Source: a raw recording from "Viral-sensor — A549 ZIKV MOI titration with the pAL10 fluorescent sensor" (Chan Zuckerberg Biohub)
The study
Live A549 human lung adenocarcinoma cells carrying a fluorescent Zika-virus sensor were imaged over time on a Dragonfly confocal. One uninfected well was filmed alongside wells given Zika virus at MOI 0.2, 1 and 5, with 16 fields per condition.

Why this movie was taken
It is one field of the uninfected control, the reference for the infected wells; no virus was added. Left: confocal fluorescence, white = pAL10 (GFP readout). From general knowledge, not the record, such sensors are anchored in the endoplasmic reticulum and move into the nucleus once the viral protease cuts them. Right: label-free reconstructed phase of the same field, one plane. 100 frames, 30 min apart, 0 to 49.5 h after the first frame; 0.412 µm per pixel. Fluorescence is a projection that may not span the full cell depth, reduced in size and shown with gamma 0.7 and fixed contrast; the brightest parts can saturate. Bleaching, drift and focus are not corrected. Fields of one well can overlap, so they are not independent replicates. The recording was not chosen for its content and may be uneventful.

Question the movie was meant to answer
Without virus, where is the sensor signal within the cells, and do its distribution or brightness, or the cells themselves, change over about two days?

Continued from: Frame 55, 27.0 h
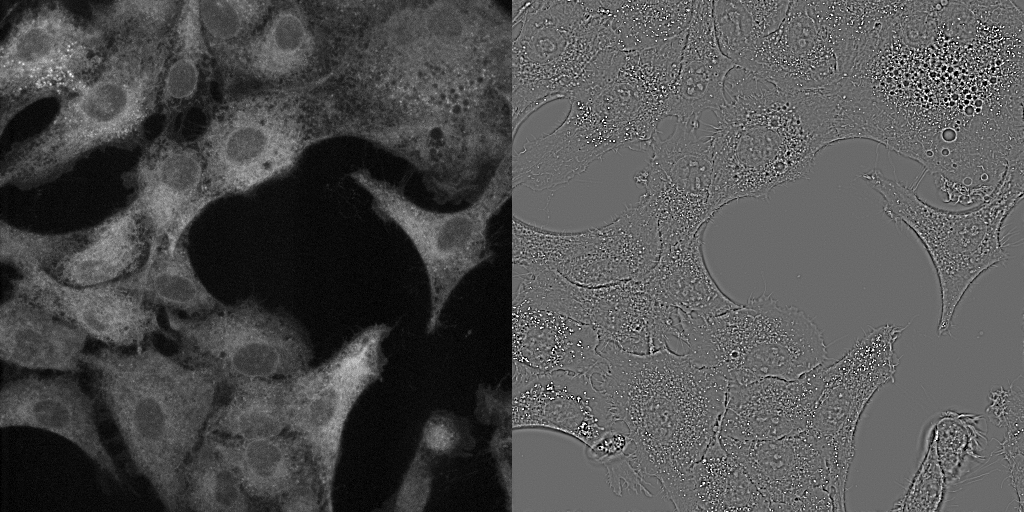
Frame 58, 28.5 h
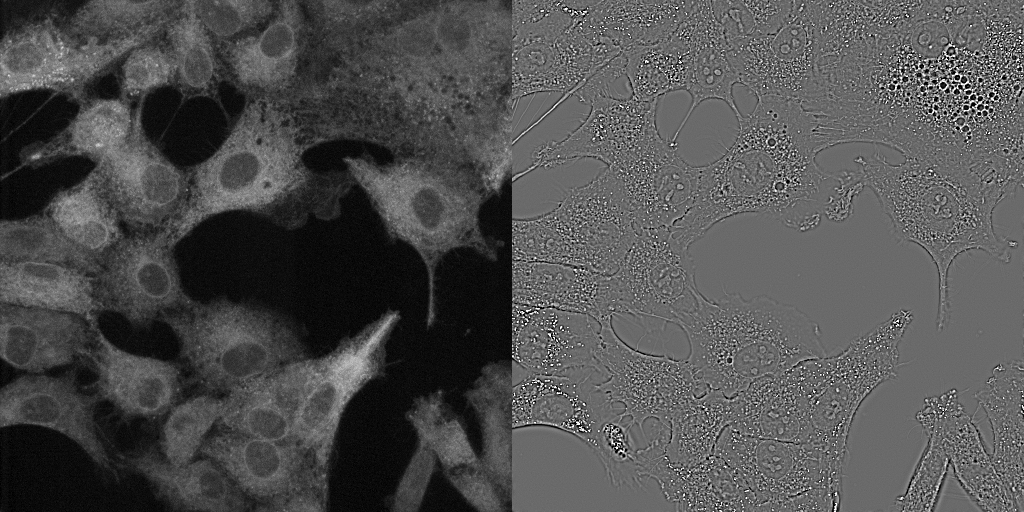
Two uninfected cells have probably divided almost in step, and the sensor again shows no lasting nuclear accumulation. In the granule-ringed upper-left cell and the broad lower-island cell, the nucleus loses its smooth outline by 27.5 h. By 28.0 h both cells have contracted amid retraction fibres, each around an irregular sensor-poor core, as expected if the nuclear envelope breaks down and ER is excluded from chromosomes and spindle. At 28.5 h two small cells replace each parent.

One island daughter already shows a rimmed nucleus dimmer than its ER. The lower daughter of the upper pair is still compact and bright across its centre, probably from thickness rather than cleavage. The intense spot at its parent's edge at 28.0 h lies outside the sensor-poor core and may be packed ER; a similar spot later sits on a strand beside the daughter.

The polarised upper cell appears to extend a thin, sensor-poor ruffle toward the right-hand cell, whose tail narrows to a stalk. At lower right, a dark cleft separates two bodies by 28.0 h where one compact cell lay, so the earlier rounding was probably mitotic, not detachment.

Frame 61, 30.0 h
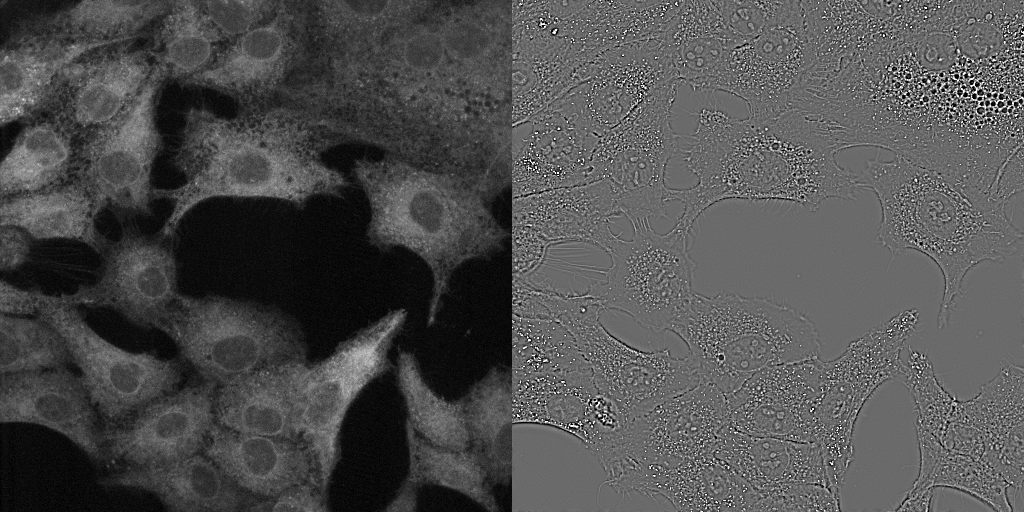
The daughters of the latest divisions re-spread and restore the interphase sensor pattern. The lower daughter of the upper pair, bright across its centre at 28.5 h, shows a rimmed nucleus dimmer than its ER by 29.0 h, and its sister does by 29.5 h. The remaining compact island daughter flattens and does the same. Their brief central brightness was therefore probably thickness, not cleavage.

At the left margin, a flat cell with a sensor-poor nucleus contracts abruptly between 29.5 and 30.0 h into a small rounded body, leaving long parallel retraction fibres. This could be mitotic rounding or adhesion failure.

The polarised upper cell changes direction: its thin ruffle shrinks by 29.0 h, then a new lobe enters the gap on its opposite flank at 29.5 h and broadens by 30.0 h. Its tail toward the island narrows into a taut process, while the neighbouring cell above the island draws upward, leaving fibres across a fraying contact.

The lower-right pair flattens side by side. A dark line still separates the two bodies, and the upper one extends a tapered process toward the island's bright edge cell, as daughters re-spreading after division would.

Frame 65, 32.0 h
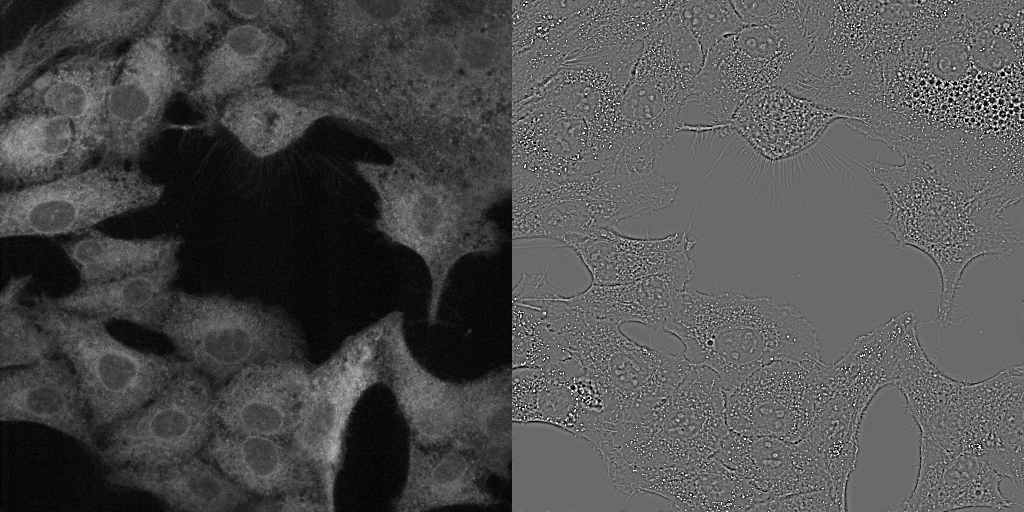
The polarised upper cell has probably entered mitosis. It keeps an outlined, sensor-poor nucleus through 31.5 h, then by 32.0 h it has contracted amid radiating retraction fibres, with an irregular, darker core where the nucleus was. This fits envelope breakdown and ER exclusion from the spindle region, though chromosomes are unlabelled. It first loses its broad hold on the island: the tail frays at 30.5 h, swings onto the upper-left cells and leaves only fine threads to the island cell, which are lost by 32.0 h. A taut process still ties it to its left neighbours, as adhesions often persist through mitotic rounding.

The contracted left-margin cell re-spreads from 30.5 h and settles beside that island cell with one visible nucleus. Adhesion failure and division with a sister beyond the margin both remain possible. Above it, an elongated cell advances into the gap.

At lower right, the upper of the two recent daughters joins the island's bright edge cell by 31.0 h, and the contact broadens into an arch. Both daughters now show rimmed nuclei, the clearer one dimmer than its ER, which confirms two cells.

The right-hand cell's nucleus blurs at 32.0 h, perhaps early mitosis or focus; other resolvable interphase nuclei remain sensor-poor.

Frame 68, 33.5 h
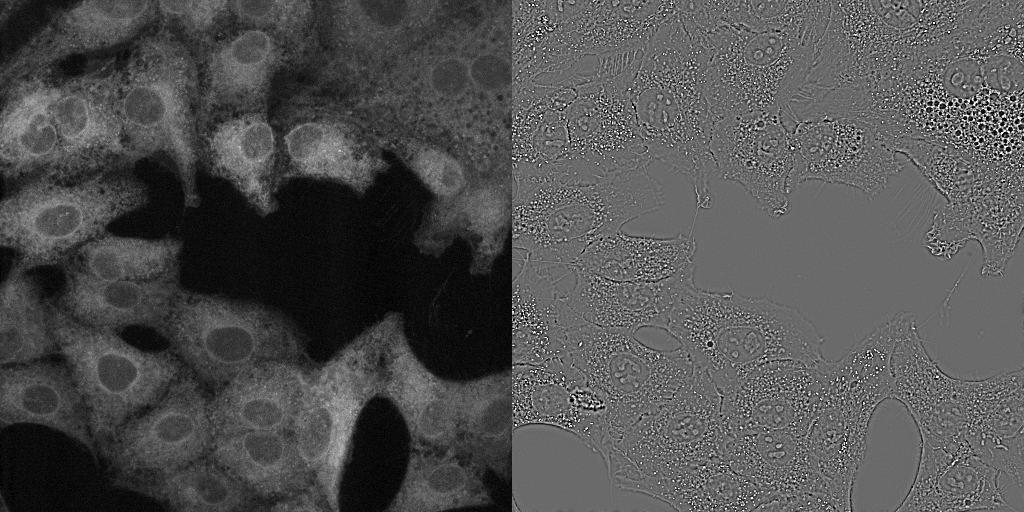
The polarised upper cell completes division, which supports mitosis at 32.0 h. By 32.5 h two compact cells face each other across a gap, each bright across its centre. By 33.0 h both have spread enough to show nuclei dimmer than their ER, and by 33.5 h these have crisp rims. The brief central brightness again fits thickness, while the rims suggest envelope reassembly without lasting nuclear sensor. As the daughters flatten, their ER opens into a visible mesh. One sends out a thin, sensor-poor ruffle at 33.0 h, probably actin-rich, that is gone by 33.5 h.

The right-hand cell has probably divided too, so its blurred nucleus at 32.0 h was likely early mitosis. It drops its tail and rounds up amid retraction fibres by 32.5 h, leaving a faint fluorescent trail. Two round bodies lie there at 33.0 h, then spread and ruffle; one shows a sensor-poor nucleus by 33.5 h, the other is unresolved.

An upper-left cell meanwhile extends a tapered process into the gap.

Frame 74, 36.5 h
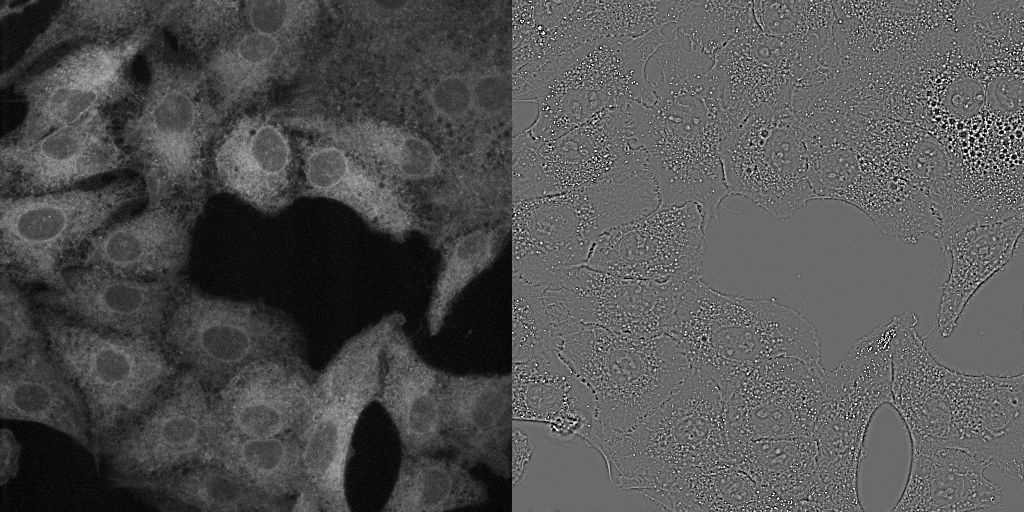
The uninfected cells close part of the open substrate by joining protrusions and then spreading. By 34.0 h, the upper-left cell's tapered process has lengthened while the cell below ruffles toward it. They meet by 34.5 h, enclosing a pocket that shrinks to narrow slits by 36.5 h as the process widens and that cell's body spreads. Contact probably stabilises the bridge, letting actin-driven spreading fill behind it.

The former polarised upper cell's daughters flatten and keep contact. One sends a ruffle into the gap at 35.0 h, and by 36.0 h their free edges form smooth concave arcs, as expected for actomyosin tension between adhesions.

The right-hand cell's daughters part by 35.5 h. One settles beside these sisters; the other elongates with a trailing point. Both now show sensor-poor nuclei, supporting the inferred division.

One left cell has persistent bright specks over its nucleus, perhaps nuclear-envelope folds, not diffuse filling. No new division is visible.

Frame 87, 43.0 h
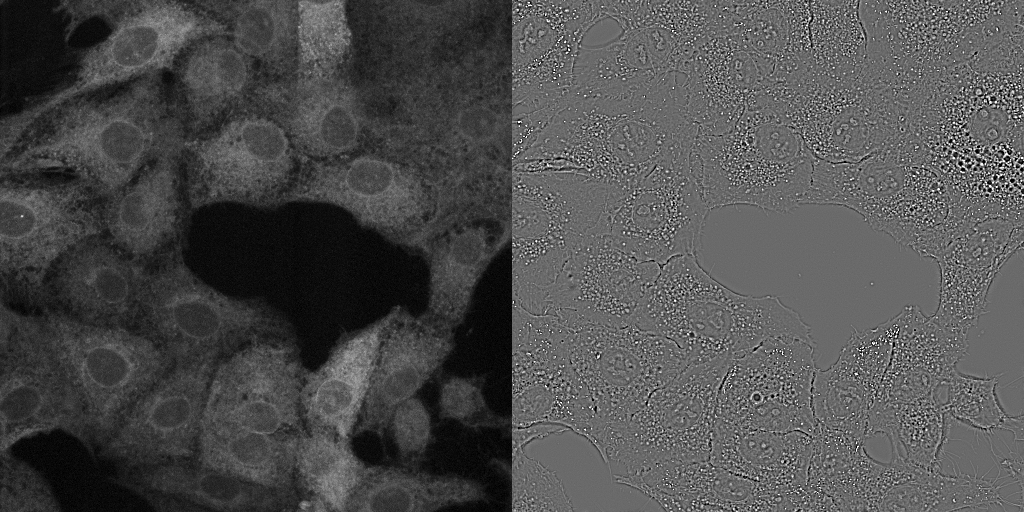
Two more uninfected cells divide, and the sensor again stays out of the nuclei. The long, bright cell beside the island's oval gap is spread at 38.5 h; by 39.0 h it has contracted amid retraction fibres, with irregular sensor-free patches where the nucleus was, and at 39.5 h two small round cells replace it. By 41.0 h both have re-spread around nuclei dimmer than their ER. This cell was already about twice as bright as the typical cell area before dividing, and its upper daughter stays bright after spreading, so much of its brightness is probably higher expression. At lower right, a cell rounds around a dark core at 42.5 h, and two small cells lie amid retraction fibres by 43.0 h.

The right-hand elongated cell lowers its pointed end and meets the island by 43.0 h, sealing the large gap into an enclosed hole with smooth edges, probably under actomyosin tension. Among the left cells, the slit reopens to an oval by 40.0 h, then nearly closes by 43.0 h as cells spread inward.

A narrow, bright, straight-sided cell enters at the top edge from about 40 h. The upper cells dim as they flatten, though bleaching could contribute. The left nucleus keeps one discrete speck without filling.

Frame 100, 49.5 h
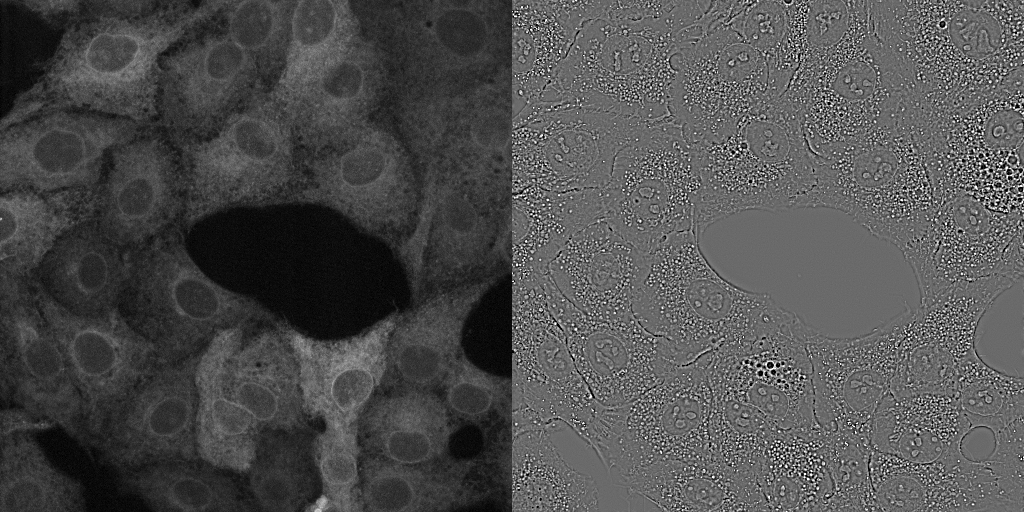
The two small lower-right daughters spread between 44.0 and 46.0 h, and both show rimmed nuclei dimmer than their ER. Their spreading, with that of their neighbours, closes most of the open substrate there to a small round hole by 49.5 h.

The large hole shrinks only modestly, from about 4,000 to 3,400 µm², but rounds into an oval. The bright cell below it widens its free edge, fills the pointed notch by 47.5 h, and by 48.5 h has arms reaching both ways along the rim. Protrusion probably fills the notch while actomyosin tension smooths the edge. Its brightness follows this changing outline and persists as the cell spreads, so higher expression probably contributes more than thickness alone. The bright top-edge cell likewise reveals a rimmed nucleus dimmer than its ER by 47.0 h.

An island cell accumulates large, round, sensor-free vesicles, a few at 43.5 h and a dense cluster from 45.0 h, perhaps lipid droplets or vacuoles.

At the end, resolvable nuclei remain sensor-poor: two days of migration, division and crowding produced no lasting cleavage-like pattern.

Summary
PAL10 is probably tethered to the ER until a viral protease frees its GFP fragment to enter the nucleus; a published reporter of this design works that way (PMC9640912). In these virus-free A549 cells it stayed in a cytoplasmic mesh with nuclear rims. Small, separated groups at 0 h became a nearly continuous sheet by 49.5 h. Until about 25 h, cells repeatedly protruded, made and broke contacts, and reversed polarity, probably by shifting actin assembly and myosin contraction; the bright stalk at 13.0 h was one such withdrawing lamella. Division and arrival from outside the field both added cells. Probable divisions ended near 3.5, 11.5, 15.0, 19.5, 22.0, 23.5, 24.0, 28.5 (two cells), 32.5, 33.0, 39.5 and 43.0 h, with one at lower right between 26.5 and 28.0 h and a less complete view of one at the field edge near 21.5 h. In the best-seen cases, the cell rounded around a sensor-poor core, and its daughters soon regained rimmed, dim nuclei, consistent with nuclear envelope reassembly. From 25 h, bridging cells closed most gaps, leaving a large smooth-edged hole and a few smaller openings.

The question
The sensor lies in the cytoplasmic ER pattern. Nuclei sampled at 0, 13.0, 23.0, 30.0 and 49.5 h had about 0.5 to 0.9 of the intensity around them, whereas the strongly filled nuclei in an MOI 5 field of the same dataset reached about 2 to 10 times their surroundings. The movie answers the localisation question clearly for this field: no lasting nuclear accumulation appears. Compact cells, such as daughters at 28.5 h, can look bright over the nucleus, but this fades as they flatten. The cells themselves change greatly through migration, division and crowding. Brightness is answered only partly: the median over cell-covered area falls by nearly half, while one bright lineage keeps roughly its brightness from 13.0 to 49.5 h. Uniform bleaching alone therefore does not readily explain the fall; flattening, a changing mix of cells, expression and focus remain. Brief nuclear entry between frames could be missed.

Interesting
1. Withdrawing cells leave fibres and beaded, sensor-bearing trails (13.5, 19.0, 23.0 h). In other cells, migrasomes form by local swelling of retraction fibres (PMC9950420), so these may be migrasomes or torn membrane containing ER. That cells deposit them is fairly sure; their identity is not. A tetraspanin-4 label, a separate ER marker and electron microscopy would test this.

2. Single cells build up clusters of large, round vesicles, the uppermost cell from about 11.5 h and an island cell from about 43.5 h, while their neighbours do not. Phase texture within cells shows no steady rise over the movie, so this is probably not a general effect of crowding or medium ageing. Lipid droplets, vacuoles or macropinosomes are guesses. Neutral-lipid dye, lysosomal dye and a fluid tracer would separate them.

3. The large hole becomes rounded and shrinks only modestly between 43.0 and 49.5 h, by about 15%, although cells spread around it. Edge tension may oppose protrusion, or the movie may simply end too early. The shape change is clear; the mechanism is a guess. Imaging F-actin and myosin, laser-cutting the rim and partly inhibiting myosin would test it.

